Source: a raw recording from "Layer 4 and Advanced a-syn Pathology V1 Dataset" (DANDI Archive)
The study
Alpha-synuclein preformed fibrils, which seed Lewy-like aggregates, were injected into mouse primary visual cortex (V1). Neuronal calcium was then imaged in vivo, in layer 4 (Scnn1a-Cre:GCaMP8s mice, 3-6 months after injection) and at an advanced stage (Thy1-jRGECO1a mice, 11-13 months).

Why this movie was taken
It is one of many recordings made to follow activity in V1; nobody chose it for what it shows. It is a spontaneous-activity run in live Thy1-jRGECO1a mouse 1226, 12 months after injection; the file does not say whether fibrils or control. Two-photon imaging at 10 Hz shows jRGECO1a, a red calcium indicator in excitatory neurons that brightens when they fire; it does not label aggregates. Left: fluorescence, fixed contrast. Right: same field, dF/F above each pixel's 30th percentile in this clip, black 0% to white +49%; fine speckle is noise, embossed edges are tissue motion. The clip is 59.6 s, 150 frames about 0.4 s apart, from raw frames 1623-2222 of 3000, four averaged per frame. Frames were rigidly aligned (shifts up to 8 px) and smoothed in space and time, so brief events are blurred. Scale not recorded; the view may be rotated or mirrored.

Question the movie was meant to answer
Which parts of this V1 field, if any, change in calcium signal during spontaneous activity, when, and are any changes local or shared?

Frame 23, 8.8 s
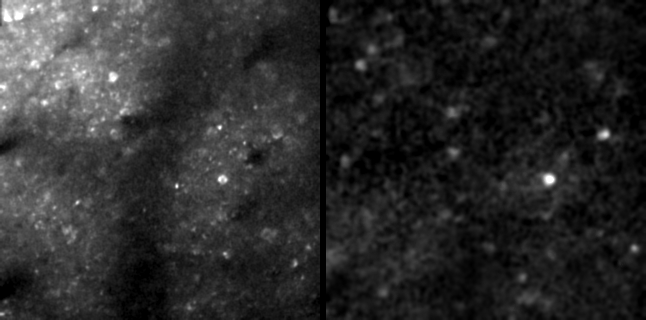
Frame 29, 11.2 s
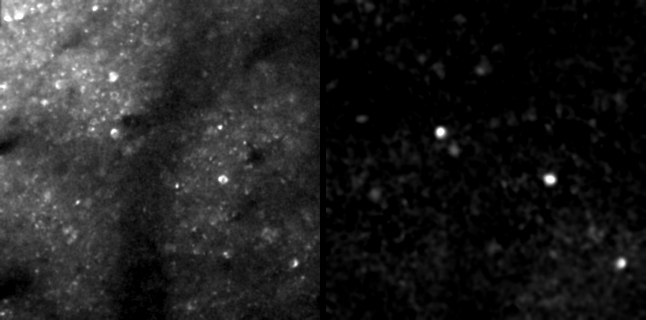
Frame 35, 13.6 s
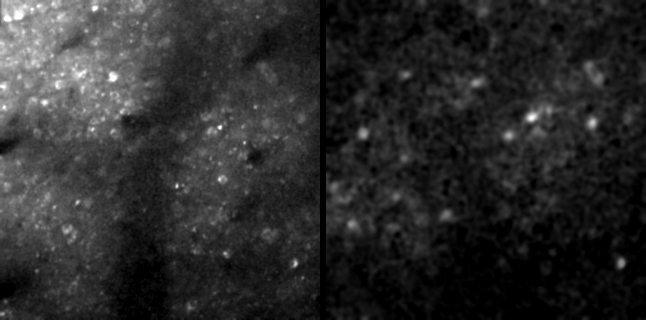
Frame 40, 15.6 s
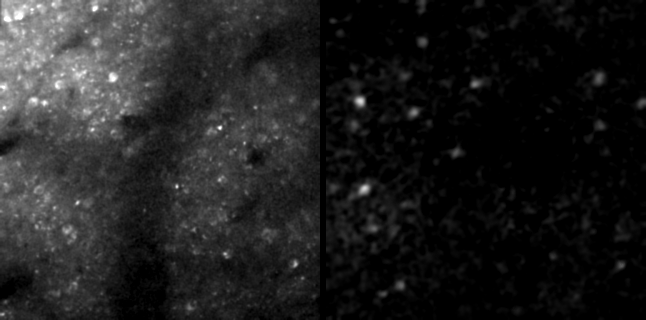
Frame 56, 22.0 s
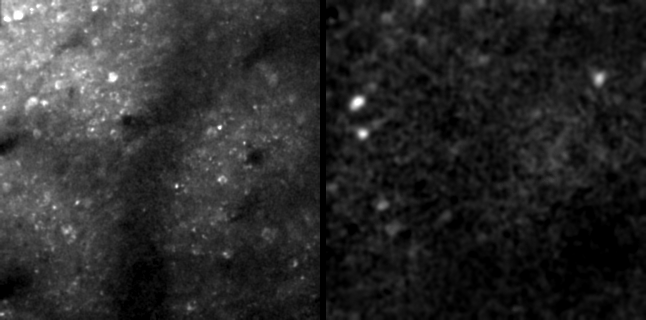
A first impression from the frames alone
One neuron fires in bouts spaced roughly 7-10 s apart, largely independent of shared drive. Seen: the compact soma is bright in bouts starting near 8.8, 18.4, 25.2, 34.0, 40.8 and 48.8 s, giving spacings of about 9.6, 6.8, 8.8, 6.8 and 8.0 s. Several bouts contain two or more separate peaks, and those at 18.4, 34.0, 40.8 and 48.8-49.2 s occur in near-silent neuropil. Shared neuropil rises are less regular. Known: cortical state and vessel tone fluctuate at around 0.1 Hz, and some neurons burst intrinsically. Inference: the cell may follow an infraslow drive or a slow intrinsic cycle with a refractory pause. Six post hoc bouts are few, bout starts are partly a matter of judgement, and no clear bout follows near 57 s, when the image is blurred.

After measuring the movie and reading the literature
One visual-cortex neuron fires roughly every 7.6 seconds
In one minute of spontaneous recording, one unusually active neuron brightened in clusters about 7.6 seconds apart, mostly out of step with its surroundings, but the rhythm is only marginally beyond chance, disappears when slight sideways image movement is accounted for, and cannot be called an internal clock.

The neuron is real and it fires. One ring-shaped soma between the dark band and the pit brightens by up to 71%; the change is confined to the soma and a thin attached process. It is the most persistently active of 30 active cells. Everything below concerns this one cell in one movie.

Two results count against a private clock. First, removing residual sideways image shift takes the rhythm from p 0.017 to 0.21. The shift is far too small to create the brightness change, but it may mark movement or arousal that also drives the cell; regression could equally have removed real activity. Second, bouts every 7-10 s depend on choices. The list includes a weak bout at 25 s but omits an equal one at 4 s. One fixed rule gives intervals of 4.4, 10, 7.2, 8.4, 6.4 and 8.0 s; a higher threshold opens a gap of about 16 s. A quarter of random simulations reach as regular a list once rules are searched. By the reader's own criterion the claim is fragile.

In its favour, the uncorrected trace has a spectral peak at 0.133 Hz and low autocorrelation maxima near 7.6, 15.2 and 22.6 s. Random or refractory trains rarely do as well (p 0.0015-0.0135), and no single 6 s stretch creates it. It survives changes of ROI, neuropil weight and sharpness correction, and averaging noise does not produce it. Corrected for 30 cells, p is 0.042. Line power under bout permutation is not significant (0.076-0.168).

Three of 30 cells here reach p < 0.02, at 7.6, 6.8 and 9.8 s; none of 96 does in five other movies. The test finds rhythms with 0.5 s jitter 87% of the time but 1 s jitter only a third of the time.

Independence from shared drive is mostly right: correlations with neuropil, global signal and other cells' activity are near zero. But the 8.8 and 52 s peaks coincide with high neuropil, and two somata co-vary at about 0.5.

I infer clustered firing that looks paced over few cycles as most likely (50%), then movement or arousal drive (33%), then an intrinsic cycle (10%). Arousal-linked infraslow fluctuation and slow cortical bursting are in print. Injection status is unknown, so nothing ties this to fibrils. No source paper was found. The full 3000 frames with behaviour would settle it.

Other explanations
1. Slow movement, behaviour or arousal drive reaching this cell (about 33%). FOR: sideways image shift relates to it (r -0.43, shift p 0.031), has power at 0.067 and 0.117-0.133 Hz, and removing it abolishes significance (p 0.21); its ROI trace has the strongest link to that shift of 30 cells (r -0.47). AGAINST: p 0.156 once lags are searched; 2 of 30 cells relate at p < 0.05, about chance; the shift itself is not significantly rhythmic (comb 0.15, p 0.55); regression can also remove real activity. No behavioural record.
2. Slow intrinsic cycle with refractory pause (about 10%). FOR: several peaks in quiet neuropil. AGAINST: doublets 2-3 s apart, two co-varying somata, loss after motion regression. Imaging alone cannot separate intrinsic from synaptic.
3. Vessel tone (about 3%). FOR: the dark pit's area has its top bin at 0.133 Hz; lagged r 0.24 exceeds all shifts, though small. AGAINST: zero-lag r 0.16, p 0.053; 0 of the other 4 dark structures relate.
4. Motion or focus artefact making the brightness changes (about 3%). AGAINST: 0.15-0.21 px residual shift is too small for 70% dF/F with a soma-wide average (inference); removing sharpness leaves the rhythm (0.53, p 0.016); 5 of 6 static spots show r below 0.2 in size. FOR: the sixth has r 0.46.
5. Fibril pathology: untestable; injection status unknown, aggregates unlabelled.

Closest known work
Nearest: PMC6458908 (opened in passages), mouse medial prefrontal spiking. Same: single neurons have infraslow fluctuation that need not follow the population and is largely set by arousal, with V1 precedents cited. Differs: 1/f spectra rather than a narrow line, electrodes, no synuclein. Left as new: at most one V1 cell with a marginal 7.6 s line.
PMC4908144 (opened in passages): layer 6b somatosensory slice neurons burst rhythmically and intrinsically, mean 0.4 Hz, range 0.1-0.8 Hz. Differs: slice, layer.
PMC12021030 (opened in passages): quasi-periodic multi-second arousal-linked spiking cascades, including mouse visual cortex. Differs: shared by many neurons.
PMC7244196 (opened in passages): accessory olfactory bulb calcium rhythms in awake mice, dominant 0.14-0.60 Hz. Differs: region, synchrony.
PMC8643497 (opened in passages): two-photon S1 imaging 9 months after striatal fibrils, more frequent transients; no single-cell rhythm in passages read.
PMC8376248 (opened in passages): spontaneous V1 ensembles and locomotion-correlated cells; no single-cell rhythm in passages read.

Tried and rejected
Rejected: neuropil contamination (r 0.05 corrected; rhythm survives its removal); focus or sharpness (r 0.17); ROI choice; averaging and smoothing as source (0.1% of noise runs); vessel drive (4 of 5 dark structures null); shared field rhythm (r -0.03). Not rejected: sideways motion as a marker of a shared driver. Failed: matching the cell in two other movies of mouse 1226. Not robust: the reader's bout-interval regularity.

